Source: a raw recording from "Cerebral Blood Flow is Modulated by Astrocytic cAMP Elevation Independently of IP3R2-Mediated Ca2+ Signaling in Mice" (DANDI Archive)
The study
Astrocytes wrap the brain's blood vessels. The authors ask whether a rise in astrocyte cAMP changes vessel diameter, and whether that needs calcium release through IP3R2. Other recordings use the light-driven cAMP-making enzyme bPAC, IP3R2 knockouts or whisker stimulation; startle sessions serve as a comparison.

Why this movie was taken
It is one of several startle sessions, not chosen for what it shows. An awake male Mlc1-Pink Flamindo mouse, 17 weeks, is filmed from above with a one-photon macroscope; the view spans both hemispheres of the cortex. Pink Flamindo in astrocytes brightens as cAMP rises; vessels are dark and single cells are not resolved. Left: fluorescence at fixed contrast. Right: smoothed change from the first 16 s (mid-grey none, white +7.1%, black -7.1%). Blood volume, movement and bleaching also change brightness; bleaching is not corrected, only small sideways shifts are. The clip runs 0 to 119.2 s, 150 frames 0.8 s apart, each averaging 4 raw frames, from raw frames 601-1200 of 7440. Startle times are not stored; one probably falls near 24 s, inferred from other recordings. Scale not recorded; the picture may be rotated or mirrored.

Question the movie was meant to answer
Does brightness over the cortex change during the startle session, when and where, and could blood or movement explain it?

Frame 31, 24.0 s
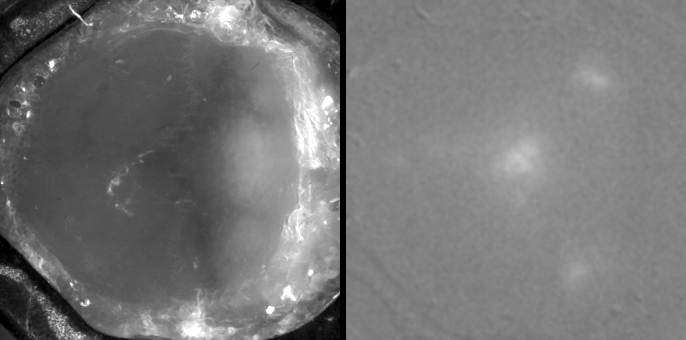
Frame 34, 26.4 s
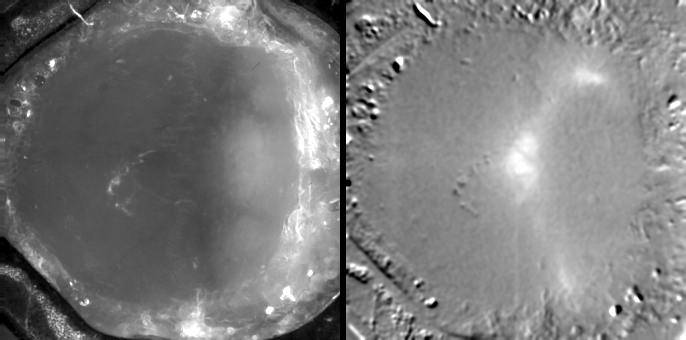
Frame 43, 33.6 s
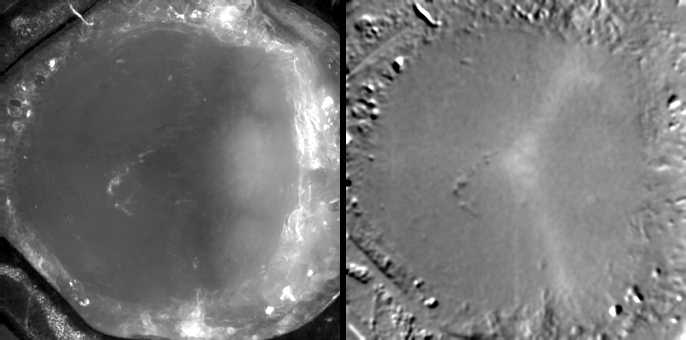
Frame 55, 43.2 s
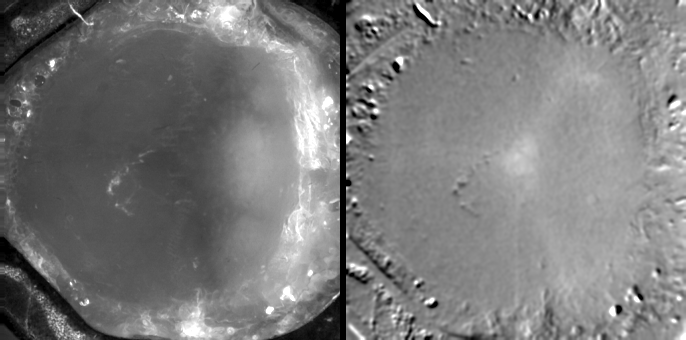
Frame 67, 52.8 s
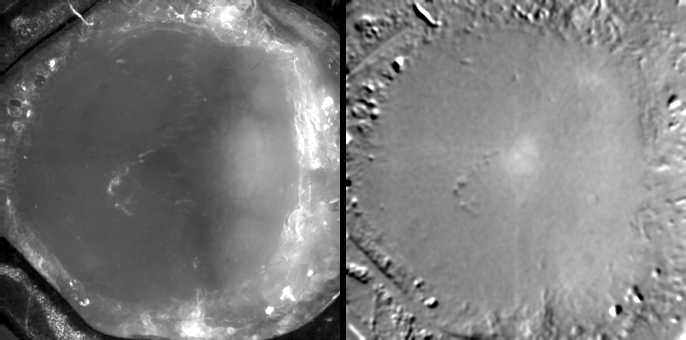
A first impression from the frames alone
A fixed three-armed structure brightens in three repeated, equal-sized, switch-like bouts. Seen: the same branches brighten from 24.0, 52.8 and 97.6 s. Each time the patch average reaches about 6% (its core is clipped by the map), and it then collapses within one to three 0.8 s frames. Size neither fades nor grows. Established: haemoglobin absorbs the sensor's light, so thinning a blood layer brightens whatever lies beneath it. Inference: this is the confluence of the venous sinuses moving between a filled and an emptied or flattened state, with a ceiling set by the blood available to lose. The direction is a puzzle, because straining usually raises venous pressure and should distend large veins. The brain or its fluid pressing up against the skull and flattening the sinus may therefore fit better than simple drainage. No vessel outline or muscle record confirms either.

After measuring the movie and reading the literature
Brain's large drain veins pale during startle sessions
In five of five awake mice filmed in startle sessions, a three-armed pattern laid out like the brain's large collecting veins brightened for seconds, most likely because those veins briefly held less blood, although blood itself was not measured.

What cannot be tested comes first. No angiogram, reflectance channel, inert fluorophore, brain-height, pressure or muscle record exists for this movie. The pattern is seen; its cause is inferred.

The brain's blood leaves through a midline sinus that meets two transverse sinuses. A Y with this layout brightens in this mouse in 3 of 3 bouts, with the same branches (map correlations 0.95-0.97), and in 4 of 4 other startle movies. The core reaches 6.33, 6.40 and 6.30%, far above quiet steps of 0.17%.

'Equal-sized' and 'switch-like' need narrowing. The end level is common, not the size: bout two starts near 2.8% and adds 3.5%, the others 6.5%. Subtracting flanking cortex leaves 6.15, 5.67 and 5.74%; other branches vary more; a fast event at 99.2 s stopped at 3.44%. Bout one dips and decays slowly; bout three ramps. Only the ends of bouts two and three are abrupt. None of four other mice shows a common level. The ceiling is thus a weak, single-animal observation.

Movement does not explain it simply. The skull edge slips after onset and stays slipped while the Y disappears. Yet edge motion relates weakly to the Y in four movies and moderately in 216, and brain height was not measured, so a movement contribution remains possible.

Blood fits better than cAMP. The Y lies on tissue darker at rest, and the contrast shrinks at the peak, in 5 of 5 movies; venous-looking tributaries join in 216; falls of about three percent in one frame are fast for cAMP, and published air-puff startle gave no detectable cAMP rise. Against: only part of the darkness goes, the pixel correlation is modest, and one arm in 211 first darkens.

Processing: averaging four raw frames cannot make a branched pattern, but blurs timing and can flatten peaks; clipping affects only the right panel. The clip is 600 of 7440 raw frames, so later bouts that would test the ceiling are unseen.

Nearest known: Eyre 2025, opened, reports early haemoglobin loss in large midline draining and meningeal veins at locomotion onset, independent of locomotion size; Gao and Drew report dural constriction. This largely answers the reader's puzzle of direction. Pressure flattening remains a suggestion there as here. What is left is a new place and setting for a known kind of event, and a practical warning: fast brightening along sinuses should not be read as astrocyte cAMP. The source paper itself could not be read.

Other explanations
1. Astrocyte cAMP along the sinuses: about 7% for the fast bouts. Against: a rise within a frame and a fall of over 3 points in one frame, in dark vessel-shaped tissue; air puffs gave no detectable cAMP rise in PMC6981284 (two-photon, auditory cortex, not this region). For: the sensor does report cAMP; slow shoulders and slow posterior brightening were not separated from cAMP.
2. Brain height or focus change over the sinus: about 12% as the main cause, and it may accompany compression. Against: sharpness of skull-level marks changes by at most about 3%, but that tests skull focus, not brain height. For: edge motion relates weakly to the Y level (Spearman 0.19, 0.29, -0.01, 0.19, 0.48 in 213, 211, 212, 206, 216) and to its frame change (0.34, 0.26, 0.12, 0.23, 0.53). Motion and Y share time near the presumed startle, so a movement contribution is not excluded, above all in 216.
3. Lateral misregistration: under 2% here.
4. Active dural vein narrowing, or drainage by posture or breathing: within the blood explanation, about 30%; not separable from compression. Slow Y-shaped shoulders (this movie, 211, 212, 206) could be this.
5. Display clipping or averaging as the source of equal heights: clipping excluded by the left panel. Averaging 4 raw frames cannot create the Y, but can hide faster steps, overshoots and true order, and could lower short peaks.

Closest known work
Nearest: PMC11931294 (Eyre 2025), opened, passages read. Locomotion in awake mice causes a fast first fall of total haemoglobin in large midline veins draining to the sagittal sinus and in meningeal veins; its size does not follow locomotion size; compression by raised intracranial pressure is suggested, not measured. Same: fast blood loss in large superficial veins of awake mice. Differs: measured haemoglobin, barrel cortex, locomotion. Left as new: the confluence and transverse sinuses, in startle sessions, seen through a cAMP sensor; and in one mouse a repeated end level.
PMC4181491 (Gao and Drew abstract 2014), opened: most dural vessels constrict in locomotion (-11.2%), pial vessels dilate. Their full paper was not opened.
PMC12119086 (eLife 2025), opened, passages read: GFP brightens about 1% at locomotion onset by haemodynamic occlusion; the sagittal sinus is suspected to contribute. Same optics, no sinus map.
PMC6981284 (Oe 2020), opened, passages read: air-puff startle raises astrocyte calcium without a detectable cAMP rise.

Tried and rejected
Clipping as the source of equal height. Lateral slip as the source of the Y. Full emptying as the ceiling (weaker still with the wider mask). A ceiling in other mice (0 of 4). A fixed order from nodes to arms (bout 1 only). Edge motion as a simple driver: weak to moderate relation, not decisive. Literature searches with little of direct use: checks.

